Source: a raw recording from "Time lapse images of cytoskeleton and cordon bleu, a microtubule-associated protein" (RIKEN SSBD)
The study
The authors ask how microtubules affect condensate formation and actin assembly by the actin nucleator Cobl (cordon-bleu) at epithelial junctions, using cell recordings and assays with purified proteins.

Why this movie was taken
It is one condition of a cell-free TIRF actin polymerization series; others in the record are actin alone, actin + Cobl, and actin + Cobl fragment D5 + microtubules. Here 1 µM rabbit skeletal muscle actin (20% Alexa Fluor 488-labelled, grey) was mixed as monomers with 100 nM FLAG-tagged full-length mouse Cobl and 8 µM taxol-stabilized microtubules (concentrations from the general protocol). Only actin is imaged; Cobl and microtubules are not visible. Room temperature, 0.5% methylcellulose, NEM-myosin-coated glass to tether filaments. Single panel, 82 µm field, 0.16 µm per pixel, 91 frames 10 s apart, 0 to 15 min. The delay from mixing to the first frame is unknown. TIRF shows only actin near the glass. The file appears already background-subtracted (inferred) and is lightly smoothed, with fixed contrast and no bleach or drift correction; brightness cannot be compared with other movies.

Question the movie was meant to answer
How does actin at the glass surface change over 15 min when full-length Cobl and microtubules are both present?

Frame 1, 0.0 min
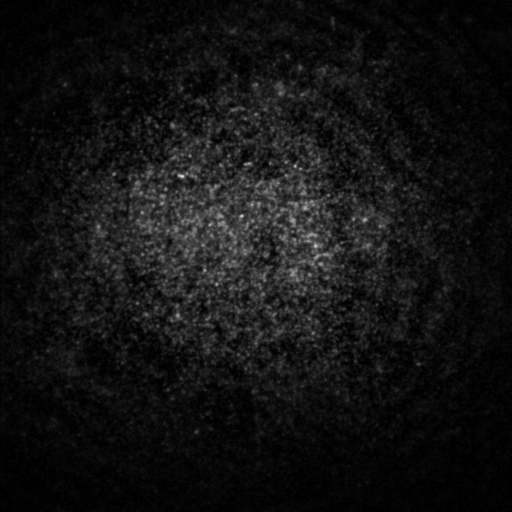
Actin in this cell-free mix is still at the very start of assembly: most of it appears to be unpolymerized, with very few filaments at the glass. Actin monomers rarely form stable nuclei unaided, because dimers and trimers fall apart quickly, but once a nucleus survives, its barbed end elongates rapidly. From published rate constants, 1 µM actin should add roughly 1.5 µm per minute. Cobl bypasses the slow step: in other work, its WH2 domains gather actin monomers into a nucleus. Cobl also associates with microtubules, so the experiment asks whether stabilized microtubules change how much actin full-length Cobl assembles, and in what arrangement. NEM-myosin, which binds filaments without moving them, holds them within the TIRF layer.

The labelled actin now gives a fine, grainy haze with scattered puncta, fitting monomers and perhaps small oligomers near the glass; its brighter centre probably reflects uneven illumination. A few puncta are elongated to about 1–2 µm and are probably young filaments, which would need only a minute or so of growth, although small aggregates could look similar. No network, bundles or long tracks that might trace microtubules are evident. Because the delay after mixing is unknown, this scarcity cannot yet be read as slow nucleation, and Cobl's position cannot be seen.

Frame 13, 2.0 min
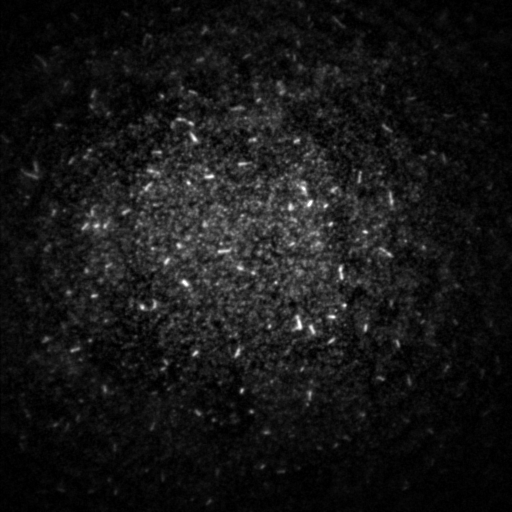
Actin has moved from sparse nuclei to a growing filament population: the few filaments seen at the start have become roughly a hundred by 2 min, mostly 1–2 µm long. Held filaments do elongate, but unequally. Two near the centre go from about 1 to 2.2 µm and from 0.9 to 1.5 µm, close to 0.5–0.7 µm per minute, whereas a third, held from the first frame, stays at about 1.3–1.5 µm. Even the faster ones fall short of the predicted 1.5 µm per minute, so the earlier estimate of filament age was probably too short. Monomer binding by Cobl, a lower active actin concentration or some blocked ends could slow growth, but such short lengths are hard to measure.

The rising number fits continuing nucleation, probably helped by Cobl, though this movie alone cannot separate that from spontaneous nucleation. Some filaments appear already over 1 µm long and others shift or vanish, so part of the gain is probably capture from solution by NEM-myosin. The filaments point in many directions, a few curved, with no shared tracks or bundles to suggest organisation along microtubules.

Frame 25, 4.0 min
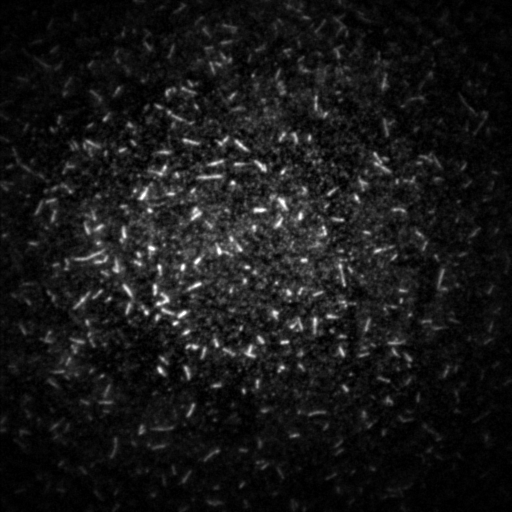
Nucleation and capture are outpacing elongation: actin goes from about a hundred filaments to two or three times that, yet most remain 1–2.5 µm long. Filaments keep appearing as short rods rather than the existing ones simply lengthening. This is what a continuing supply of new ends, probably Cobl-assisted, would produce, but NEM-myosin catching filaments grown in solution could contribute much of it.

Growth of held filaments stays modest and uneven. One lengthens from about 2.2 to 3.8 µm, near 0.8 µm per minute, but two others gain only 0.3–0.4 µm in the same time. Another goes from about 1.5 to 4 µm, but much of that comes in a single jump just before 3 min, too fast for monomer addition; end-to-end annealing, overlap with a newly landed filament, or a free end settling onto the glass are likelier.

Some filaments now touch or form V shapes, which in a filling field could be chance crossings. A few neighbours run parallel, but orientations elsewhere are mixed, so microtubule guidance is still not evident.

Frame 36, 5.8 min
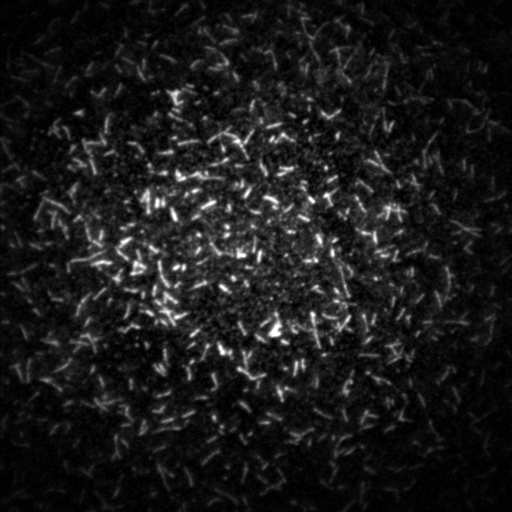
Actin is still building up mainly as more filaments rather than much longer ones: the population grows to perhaps one and a half times its 4 min size, while most filaments stay about 1–3 µm. Many short rods change place or vanish between frames, so NEM-myosin holds them loosely and capture from solution still contributes alongside any Cobl-driven nucleation.

One steadily held filament gains well under 1 µm over about 1.5 min, slower than before. Another roughly doubles to about 5 µm within 20 s just before 5 min, then barely grows, which again points to joining, landing or overlap rather than monomer addition.

Filaments now also gather into small, brighter tangles, one forming in the last 20–30 s. With no active motor, diffusion and methylcellulose crowding probably bring them together; crosslinking by Cobl is possible but untested here. Orientations remain mixed, without long microtubule-like tracks.

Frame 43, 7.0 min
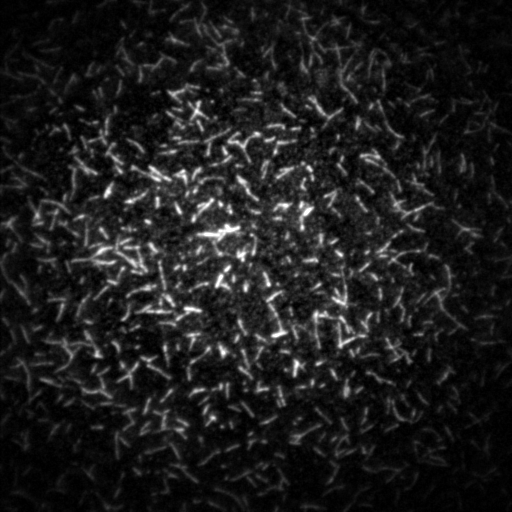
Actin keeps accumulating at the glass at about the pace of the last two minutes, while contacts between filaments become more prominent. From 5.8 to 7.0 min filament number rises by only about 15%, but total visible filament length rises by roughly 30%, and more filaments meet in V shapes, zigzags and chains of about 4–7 µm. Two well-held filaments, about 4.5 and 5.5 µm long, gain almost nothing over this interval, which could reflect blocked ends or a pause; falling free monomer is also possible, but assembly overall has not stalled. Longer profiles elsewhere probably include end-to-end contacts or overlaps as well as some growth, although annealing cannot be separated from simple touching.

The brighter tangles prove unstable: two present at 5.8 min loosen or lose filaments within about 30 s. Near the centre, a bright rod lands by 6.2 min, others join it by 6.7 min, and they then realign into a 5–7 µm overlapping array. Such turnover fits weak tethering and methylcellulose crowding better than tight crosslinking, though Cobl could still contribute weak, transient links. Without a shared axis across the field, microtubule templating remains unsupported.

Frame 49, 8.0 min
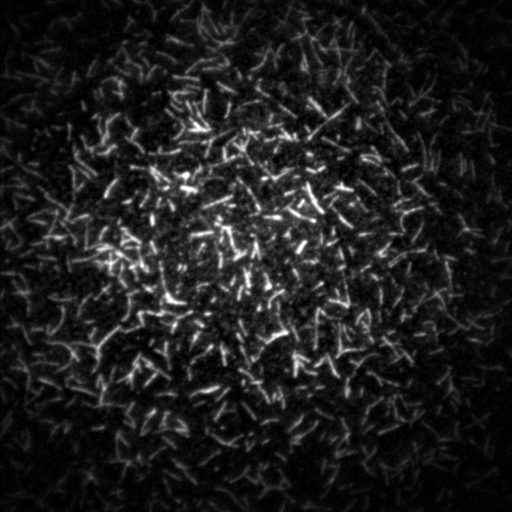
The filaments are now linking into local, partly connected clusters, while total actin at the glass rises only modestly. Contacts differ in stability. The overlapping array near the centre comes apart within about 20 s as its rods pivot away, and a compact clump that forms some 14 µm from it by 7.8 min opens 10 s later into two separate rods of roughly 5 µm. By contrast, a tangle to one side of the centre lasts the whole minute and becomes denser, so the earlier view that tangles are unstable does not fit all of them. Its persistence could reflect firmer tethering, crowding or Cobl crosslinks.

Well-anchored filaments of about 5–6 µm still barely lengthen, whereas a rod joins one filament's end by 7.8 min and stays as an L shape. Such joins also make branch-like chains, probably by contact, since no branching factor is listed in the mix. One cluster fans into near-parallel filaments, but neighbouring orientations differ, so microtubule guidance remains unproven.

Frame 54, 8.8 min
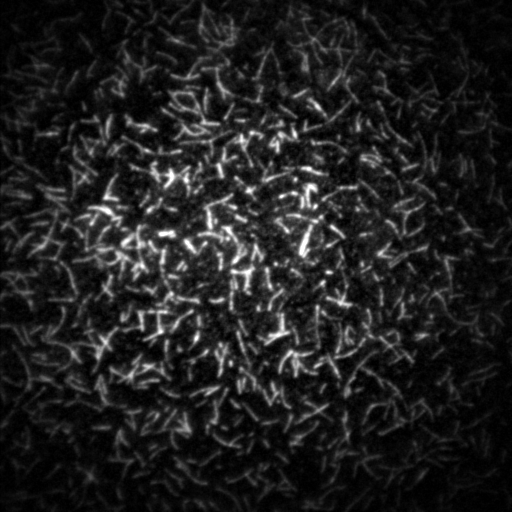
Actin is mainly rearranging its contacts, while the filament population appears to change little and elongation remains hard to detect. Two well-held filaments of about 5–6 µm keep nearly the same length over 50 s, extending the earlier plateau. Depleted monomer or blocked ends could explain this, but the movie cannot distinguish them.

Some contacts last: a short rod meets one of these filaments by 8.2 min, swings to its end by 8.3 min and still forms a corner there at 8.8 min. Nearby, a rod settles across others by 8.2 min, and this T- or comb-like group persists for about 40 s. Other contacts fail: filaments on the opposite side of the centre gather into a zigzag by 8.5 min, then partly separate and realign by 8.8 min. The previously persistent tangle also spreads into a looser mesh, weakening the case for firm crosslinking.

This mixture fits crowding and patchy tethering, perhaps with weak Cobl links. Mixed orientations still give no evidence of microtubule guidance.

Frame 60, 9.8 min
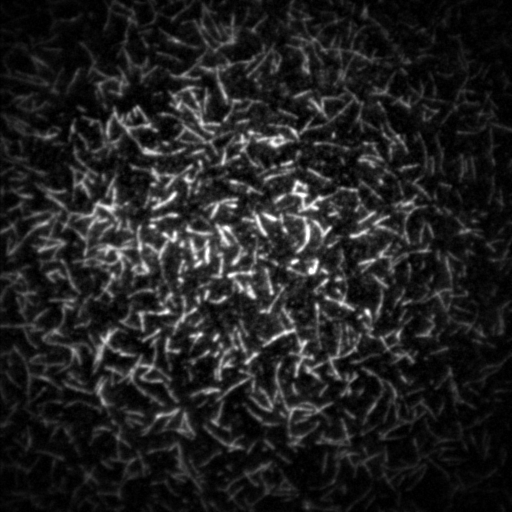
Actin is still turning short filaments into longer composite profiles, while its visible mass rises only slightly. A straight bright rod right of centre meets filaments at its end by 9.0 min, bows by 9.3 min, and then holds as a hook of about 6 µm through 9.8 min. In other work, actin's persistence length is roughly 10 µm, so thermal bending plus patchy NEM-myosin tethers could sustain this arc. Its brightness suggests overlapping filaments rather than one annealed filament.

Other joins are weak. Near the centre, rods draw into a triangle by 9.3 min, close into a loop at 9.5 min, and separate by 9.8 min. The nearby comb-like group lasts to about 9.7 min while its teeth shift, so some loose links outlive the earlier 40 s estimate. Weak Cobl links or simple crowding could explain both.

Several well-held filaments still show no clear lengthening, and orientations remain mixed, leaving microtubule guidance unsupported.

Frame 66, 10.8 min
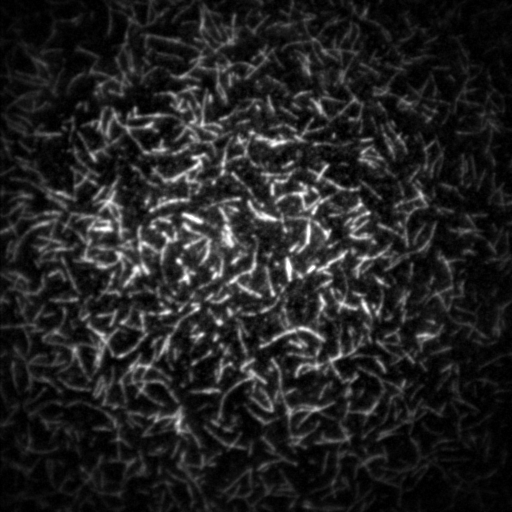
Actin is lengthening its visible profiles mainly by joining filaments that already exist, while total filament mass rises little. Below the centre, a held rod of about 5–6 µm is met at its end by a second rod by 10.7 min, and at 10.8 min the two form one smooth arch of roughly 10–11 µm. That gain within about 20 s is far too fast for monomer addition. Annealing is possible, but overlapping ends would look the same. A rod near the centre, about 4 µm long, stays nearly unchanged, so the elongation plateau holds.

Other contacts remain reversible. A small closed loop opens by 10.3 min, and a bright array left of centre at 10.7 min splits within 10 s. The hook right of centre persists for the whole interval but changes curvature, so it is flexibly tethered, not fixed. This mixture still fits patchy NEM-myosin tethering and crowding, with weak Cobl links possible. The longer profiles curve in different directions, giving no sign of straight microtubule templates.

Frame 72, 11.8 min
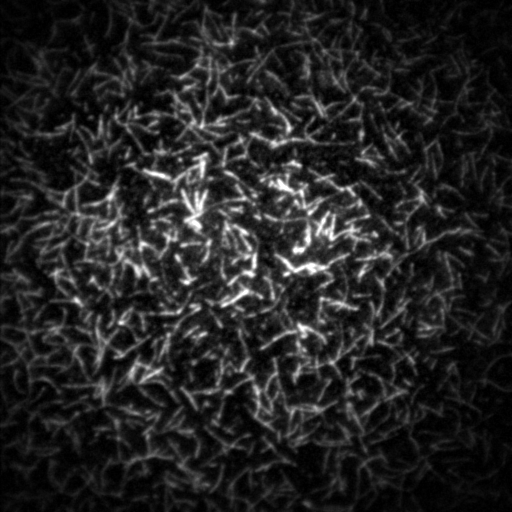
Actin is gathering into denser multi-filament contacts in the centre, while total filament mass changes little. Near the upper left of centre, an L-shaped pair gains a rod by 11.7 min, and by 11.8 min several rods of about 3–4 µm converge on one spot as a fan. Such lengths arriving within 10–20 s mean capture or pivoting of existing filaments, not growth from a Cobl nucleus. A sticky Cobl-containing point could gather their ends, but crowding could do so too.

Right of centre, rods collect into a V by 11.3 min and a continuous chain of about 11–12 µm at 11.5 min; a gap opens by 11.7 min and largely closes by 11.8 min, so its links are loose.

The arch described at 10.8 min now shows a kink and then a gap at its joint from 11.0 min, making end contact or overlap likelier than annealing. Its two rods stay much the same length, continuing the elongation plateau, and orientations still show no microtubule guidance.

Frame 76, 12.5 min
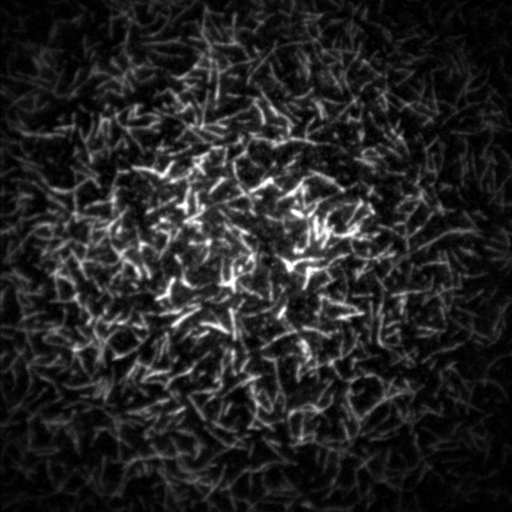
Actin filaments keep exchanging partners in the centre while total filament mass stays roughly level. The fan seen at 11.8 min comes apart by 12.0 min: its rods release from their meeting point and stand as separate, nearly parallel filaments, though a short hooked piece stays at its base. That rapid release weakens my suggestion that a sticky Cobl-containing point gathered their ends; crowding suffices, though brief Cobl links remain possible.

Right of centre, a rod of about 2.5–3 µm appears by 12.0 min, meets the chain by 12.2 min, and by 12.5 min the chain has reorganised into a V beside an L-shaped contact. Just above, parallel rods join into a zigzag at 12.2 min, then loosen into a comb by 12.5 min.

Rods of about 4 µm still appear within 10–20 s, consistent with capture or settling from solution. The two rods of the former arch remain separated and gain no clear length, so the plateau holds. Orientations remain mixed, without microtubule-like tracks.

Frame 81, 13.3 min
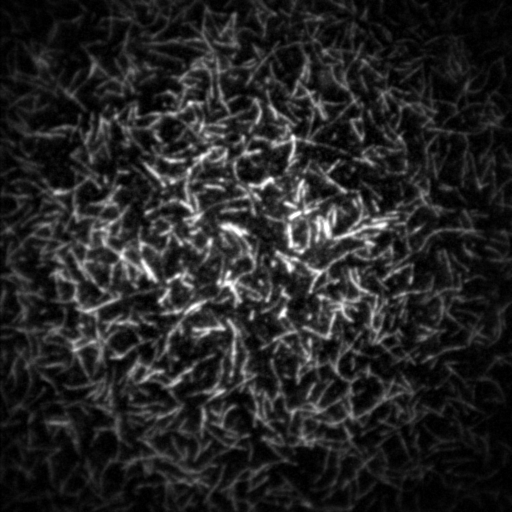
Actin keeps rearranging existing filaments into local arrays, with total filament mass roughly level. Right of centre, the comb's short rods stay side by side throughout, while the filaments beside it gather more rods from 13.0 min and by 13.2 min form a near-parallel, partly overlapping array of roughly 11 µm. That is far too fast for monomer addition. Crowding by methylcellulose favours such side-by-side packing; weak Cobl links or a hidden microtubule could also contribute, but neighbouring filaments do not share the array's axis.

New filaments still reach the glass nearly full-length: a rod of about 5 µm appears above the centre by 13.2 min and stays. Near the centre, a bright, probably overlapping array forms by 13.0 min and persists, continuing into a thinner curved filament.

Other contacts turn over: the V-shaped contact below the comb compacts by 13.2 min, then opens into a Y-shaped chain 10 s later. The former arch's two rods remain unlengthened, although another rod now meets one outer end, so the elongation plateau continues.

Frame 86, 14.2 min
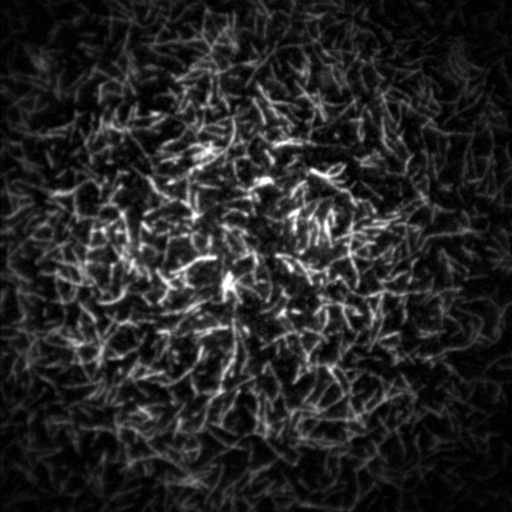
Actin continues to exchange contacts at a roughly level filament mass, but one central cluster now tightens. There, a small star of crossing filaments compacts between 13.7 and 13.8 min into a bright knot with short filaments radiating from it, and it holds through 14.2 min. Crowding on a firm NEM-myosin tether could do this; a Cobl crosslink or condensate is possible, but Cobl is unseen and earlier clusters released. Beside the knot, a bright rod of about 7–8 µm appears within 10 s at 13.7 min and then only bends, so it was captured or assembled from existing filaments rather than grown there.

Elsewhere, contacts fail. The bright central array that I said persisted disperses by 13.7 min, and the 11 µm array right of centre loosens into shorter, staggered rods, which argues against a stable microtubule template. Above the centre, filaments line up over about 10 µm at 13.7 min and separate 10 s later. The comb survives, its rods shifting.

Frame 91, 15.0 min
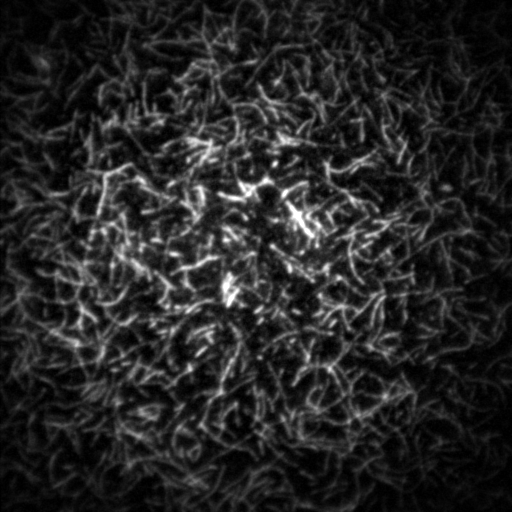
Actin ends the recording still swapping contacts at a roughly level filament mass. The bright knot near the centre keeps its place but not its structure: it draws into a compact bundle about 5 µm long by 14.8 min, then partly splits into diverging rods at 15.0 min. Its core is therefore well held, probably by NEM-myosin, with Cobl links possible, but its filaments still slide or pivot. The rod beside it stays about 7–8 µm long and dims, perhaps as overlapping filaments leave, so the elongation plateau holds.

The comb, which had outlasted its neighbours, loses its parallel order from 14.3 min, and a bright rod of about 7 µm lies across its site within 10 s at 14.8 min. That speed means capture or side-by-side assembly of existing filaments. Above the centre, a rod arriving by 14.5 min joins others in a cross, then a zigzag.

Over 15 min, actin went from sparse short filaments to a dense, loosely linked, randomly oriented mesh. Cobl's and microtubules' contributions need the comparison conditions.

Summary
Spontaneous actin nucleation is slow. In other work Cobl bypasses it by gathering monomers, while here NEM-myosin holds the resulting filaments near the glass. At 0 min actin was mostly a monomer-like haze with a few puncta or short rods. By 2 min there were roughly a hundred filaments of 1–2 µm, and by 5.8 min three to four times as many. Some held filaments grew at about 0.5–0.8 µm per minute while others barely grew, so numbers rose faster than lengths, through nucleation, capture from solution or both.

Filament number and total length kept climbing to about 9 min. From about 7 min several tracked filaments of 4–6 µm stopped lengthening, and after about 8 min the typical isolated filament stayed near 1.5–2 µm. Others touched, joined, pivoted and separated, building composite profiles. Signal still crept up by about 14% from 9.8 to 15.0 min, so "roughly level mass" holds only over short intervals. Local bundles near the centre at 15.0 min sit within a loosely linked, randomly oriented mesh.

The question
The movie partly answers it. Actin at the surface goes from sparse (0.0 min) to many separate short filaments (5.8 min), then to an increasingly connected mesh that is densest at 15.0 min. Filaments never acquire a shared axis or persistent straight tracks, so extensive microtubule templating is unsupported, though microtubules away from the glass would escape notice.

The sister recordings make a combined effect of Cobl and microtubules likely. At 2.0 min, actin alone, actin + Cobl, and D5 + microtubules show at most a few filaments, against about a hundred here; at 4.0 min they show roughly ten to thirty, against more than 250. This fits microtubules helping full-length Cobl supply filaments. It is not proof: these are mostly single recordings, the delay after mixing is unknown, capture mimics nucleation, and actin + microtubules without Cobl is missing.

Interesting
1. Full-length Cobl with microtubules gives more but shorter filaments than Cobl alone. The Cobl-only movie reaches a similar filament number only at 15 min, and its total filament length is then about twice that seen here at 5.8 min, so a simple time shift does not explain the difference. More nuclei sharing the monomer could do this; so could severing, which a WH2 fragment of human Cobl performs in vitro (PMC4559358). Confidence is moderate for the difference, low for its cause. Two-colour actin pulses and labelled Cobl would separate them.

2. Contacts form and release within tens of seconds, although the central knot keeps its place from 13.8 min. Cobl is not needed for contacts: actin alone also builds bright bundles and branch-like joins, which persist longer than those here. In denser actin, methylcellulose alone bundles filaments from about 0.2% (PMC2443286), below the 0.5% used here. Crowding on patchy tethers therefore suffices, and weak Cobl links remain unproven. Confidence is high for turnover, low for Cobl. Labelled Cobl or varied methylcellulose would test it.

3. Growth differs between filaments from the first minutes: one rod doubles while a neighbour gains almost nothing. Late on, a thin profile toward one margin reaches about 14 µm by 12.5 min and remains at 15.0 min. Blocked ends on some filaments, and joining of others, could explain this. Confidence is moderate for the difference, low for its cause. Kymographs of sparsely labelled filaments would test it.

